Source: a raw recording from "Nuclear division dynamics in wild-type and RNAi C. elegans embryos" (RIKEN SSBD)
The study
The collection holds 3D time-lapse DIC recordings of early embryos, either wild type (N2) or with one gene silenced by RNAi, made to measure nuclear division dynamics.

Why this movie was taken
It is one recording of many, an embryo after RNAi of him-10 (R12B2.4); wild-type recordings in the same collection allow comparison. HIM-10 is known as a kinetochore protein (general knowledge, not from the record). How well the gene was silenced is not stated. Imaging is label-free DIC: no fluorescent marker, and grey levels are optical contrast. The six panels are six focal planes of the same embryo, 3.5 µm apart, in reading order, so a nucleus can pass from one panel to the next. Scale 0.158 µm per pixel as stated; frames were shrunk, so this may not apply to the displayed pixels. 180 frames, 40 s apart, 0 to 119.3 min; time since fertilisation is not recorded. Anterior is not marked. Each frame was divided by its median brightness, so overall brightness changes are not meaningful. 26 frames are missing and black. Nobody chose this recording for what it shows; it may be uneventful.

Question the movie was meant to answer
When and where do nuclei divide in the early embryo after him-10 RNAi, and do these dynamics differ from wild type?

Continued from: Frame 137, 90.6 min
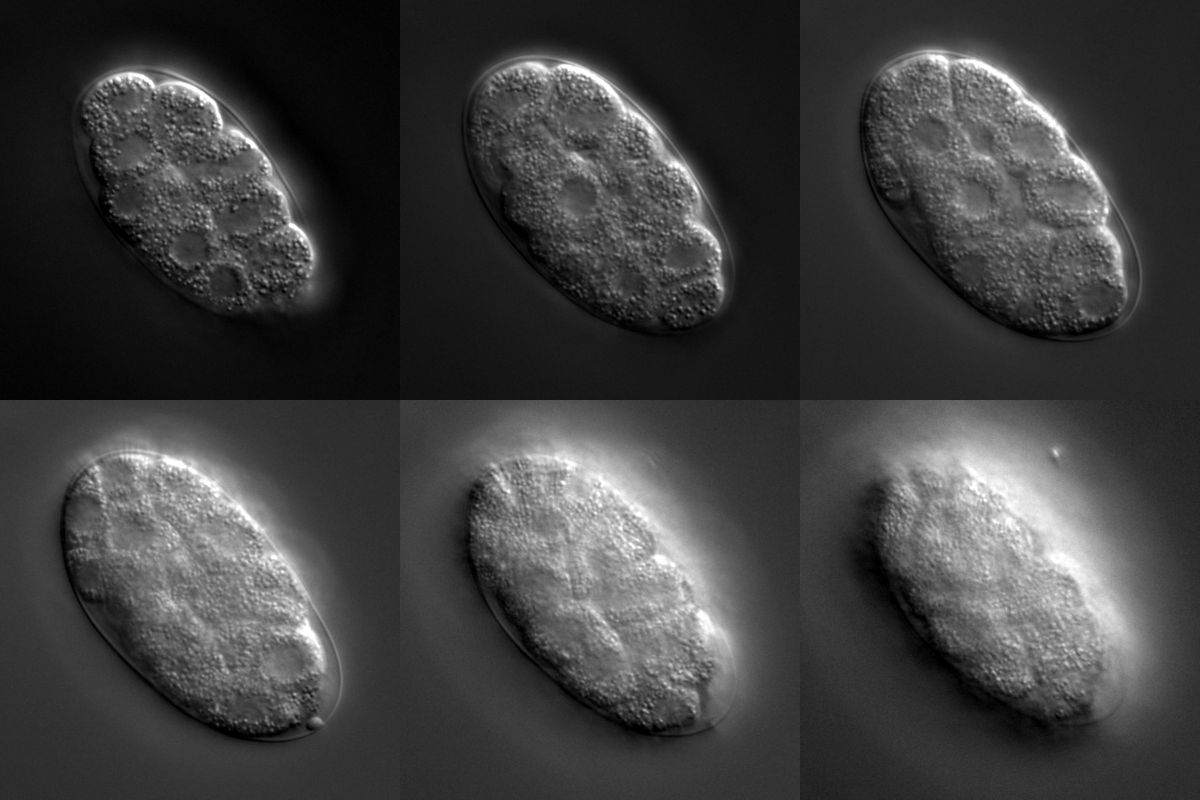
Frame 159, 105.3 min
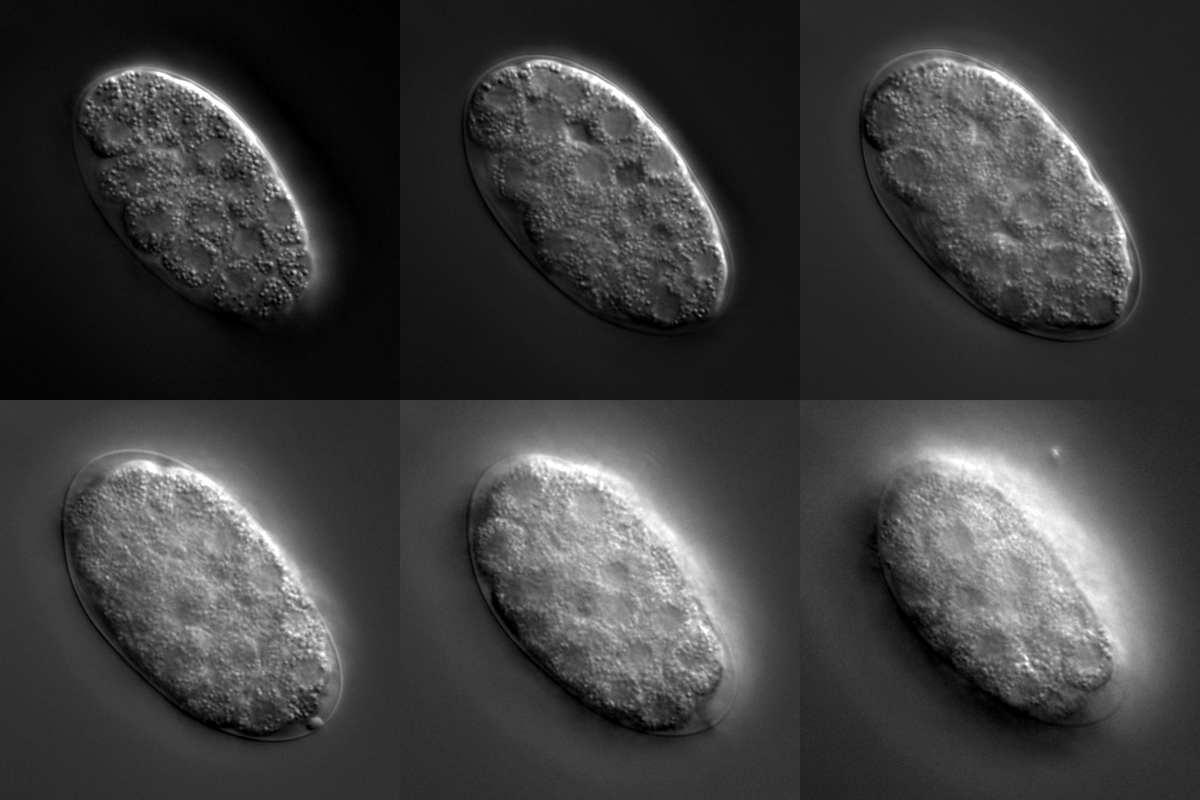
The AB lineage completes its mitotic wave, MS-derived cells follow, and the gut precursors finally divide inside the embryo. Dorsal-flank cells that were bulging apart become smaller lobes by 93.3–95.3 min, indicating cytokinesis. From 98.0 min they flatten together, and by 105.3 min this flank is smooth and lined with small, pale nuclei, as expected when mitotic rounding relaxes and volume is shared among more cells.

Ventral nuclei of MS descendants stay round through about 98 min. Elongated pale zones replace them by 99–101 min, and several smaller nuclei occupy the region by 105.3 min, so they have likely divided, a little over 20 min after their parents.

The central E-derived nucleus, by 92.7 min almost on the long axis, swells and softens at 95.3 min and loses its outline near 98.0 min; the second, deeper one fades at about the same time. An oval clear zone replaces the first at 99–101 min and a smaller nucleus by 105.3 min, consistent with division about 40 min after E's own. In the wild-type embryo the interior pair loses its outlines at about 93–95 min. A long cycle and an interior position together make ingression of the gut precursors the likely reading.

The sharp-edged cavity above these cells persists and by 102.6 min there are two, probably extracellular space of the blastocoel. No multinucleate cells are clear, but crowding limits any judgement of segregation.

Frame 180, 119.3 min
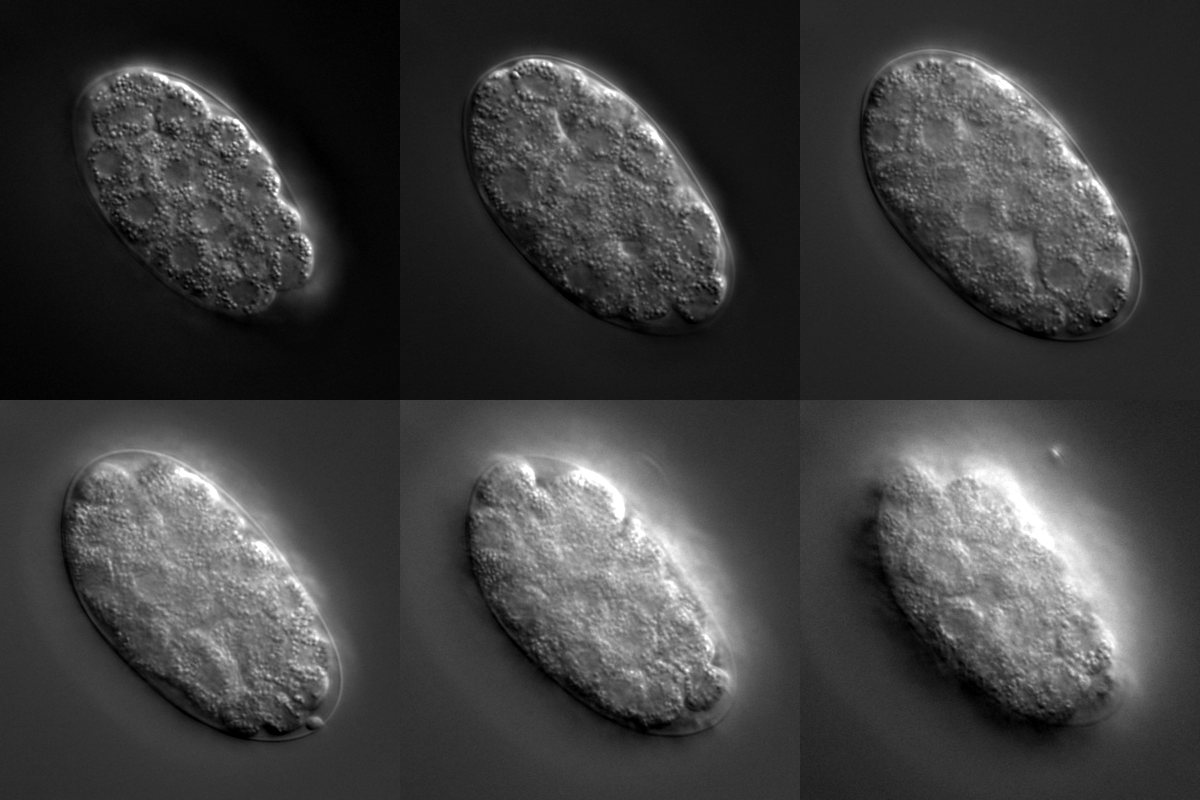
Another round of divisions is starting as the recording ends. Near-face nuclei sharpen by 112.0–114.6 min, so these cells spent the interval in interphase. The far-face cells at the dorsal posterior change first: they bulge apart from 112 min, and deep grooves separate them by 114.6–117.3 min. Their position, where C rounded up earlier, makes them probable C descendants. The dorsal flank follows, smooth at first but lobed by 117.3–119.3 min, when a cell near the anterior pole also rounds up. This is probably AB-lineage mitotic rounding with some cytokinesis, more than 25 min after the last wave, though many near-face nuclei are still intact.

The cavity above the E descendants narrows to a slit by 119.3 min, probably as cells repack around it. A second sharp-edged feature, deep in the anterior half and present since about 107 min, lengthens into a curved pale slit; its persistence favours a cleft between cells rather than a dividing cell.

Across the movie, division order, gradual AB slowing and probable gut-precursor ingression resemble wild type, and timings trail one wild-type embryo by only a few minutes. Any him-10 effect is therefore mild, hidden from DIC, or limited by partial silencing.

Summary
The early *C. elegans* embryo divides by lineage-specific clocks: polarity creates unequal cells, and each lineage then cycles at its own pace inside a rigid shell. At 0 min the pronuclei meet in the probable posterior during pseudocleavage; by 2 min they are centring and rotating. The first furrow cuts in at 6.7 min, making a larger AB and a smaller P1. AB enters mitosis before P1 (about 18.7 min; furrow at 21.3 min), and four cells with single nuclei are present by 28.7 min. ABa and ABp divide near 33–35 min, EMS by 40 min and P2 by 42.7 min, giving eight cells. AB waves then begin near 47, 65, 88–90 and probably 115–117 min, their spacing lengthening from about 14 to more than 25 min. Between waves MS divides at about 57 min and E at about 58 min, C enters mitosis near 59 min, and the MS daughters divide at about 78 min. The E daughters instead wait about 40 min, and the one followed best moves from the ventral edge to the centre, probably the start of gastrulation. Dividing cells round up, furrow and flatten again, so neighbours repack. Nuclei shrink as cells divide without growing.

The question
The movie answers the question partly. When and where nuclei divide is clear through the eight-cell stage: 21.3 min shows AB furrowing before P1 divides, 28.7 min four nuclei, and 42.7 min P2's unequal division. MS, E and C can still be followed to about 62 min and an E daughter to about 98 min. Other identities become provisional, and by 119.3 min crowding prevents complete tracking.

No clear difference from wild type is seen. Against a wild-type recording from the same collection with the same first-furrow time, spindle lengthening in the zygote and AB looks alike, AB nuclear outlines are lost at about 18.7, 33, 47 and 65 min here and about 18.7, 32, 46 and 64 min there, and the next wave is 3–4 min later here. AB elongates 13.3 min after the first furrow here, against 12.6 and 13.3 min in two wild types and about 15 min in a second him-10 embryo. So few embryos cannot separate a slight slowing from temperature or normal variation. Silencing is unverified, and DIC cannot resolve chromosomes, so missegregation remains possible.

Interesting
1. Small clear patches lie near the first division plane at 11.3–13.3 min and are not evident by 16.0 min. They could be lagging chromatin, as a kinetochore defect might leave, or spindle remnant. In oocytes, HIM-10 depletion leaves chromosomes poorly aligned and often lagging although segregation is largely accurate (PMC10329006), so a mild outcome is conceivable, but mitosis may differ. Confidence is low. Histone and tubulin markers in control and him-10 RNAi embryos would distinguish these.

2. The E daughters keep crisp nuclei from about 60 to 95 min. From 60.7 to 92.7 min one moves from about 0.6 to 0.15 of the half-width off the long axis, and the cell cap above it shrinks between about 82 and 91 min, after the MS daughters divide. I am fairly confident this is gut-precursor ingression, as in wild type, where it begins at the 26-cell stage (PMC10081768). That apical constriction drives it here is inferred; a myosin and membrane marker would test it.

3. A sharp-edged cavity lies above the E cells by about 65 min, is doubled by 102.6 min and narrows to a slit by 119.3 min. I am moderately confident it is extracellular space, probably the blastocoel; that repacking closes it is a guess. A membrane marker would confirm the space, and delaying nearby divisions by laser would test the cause.

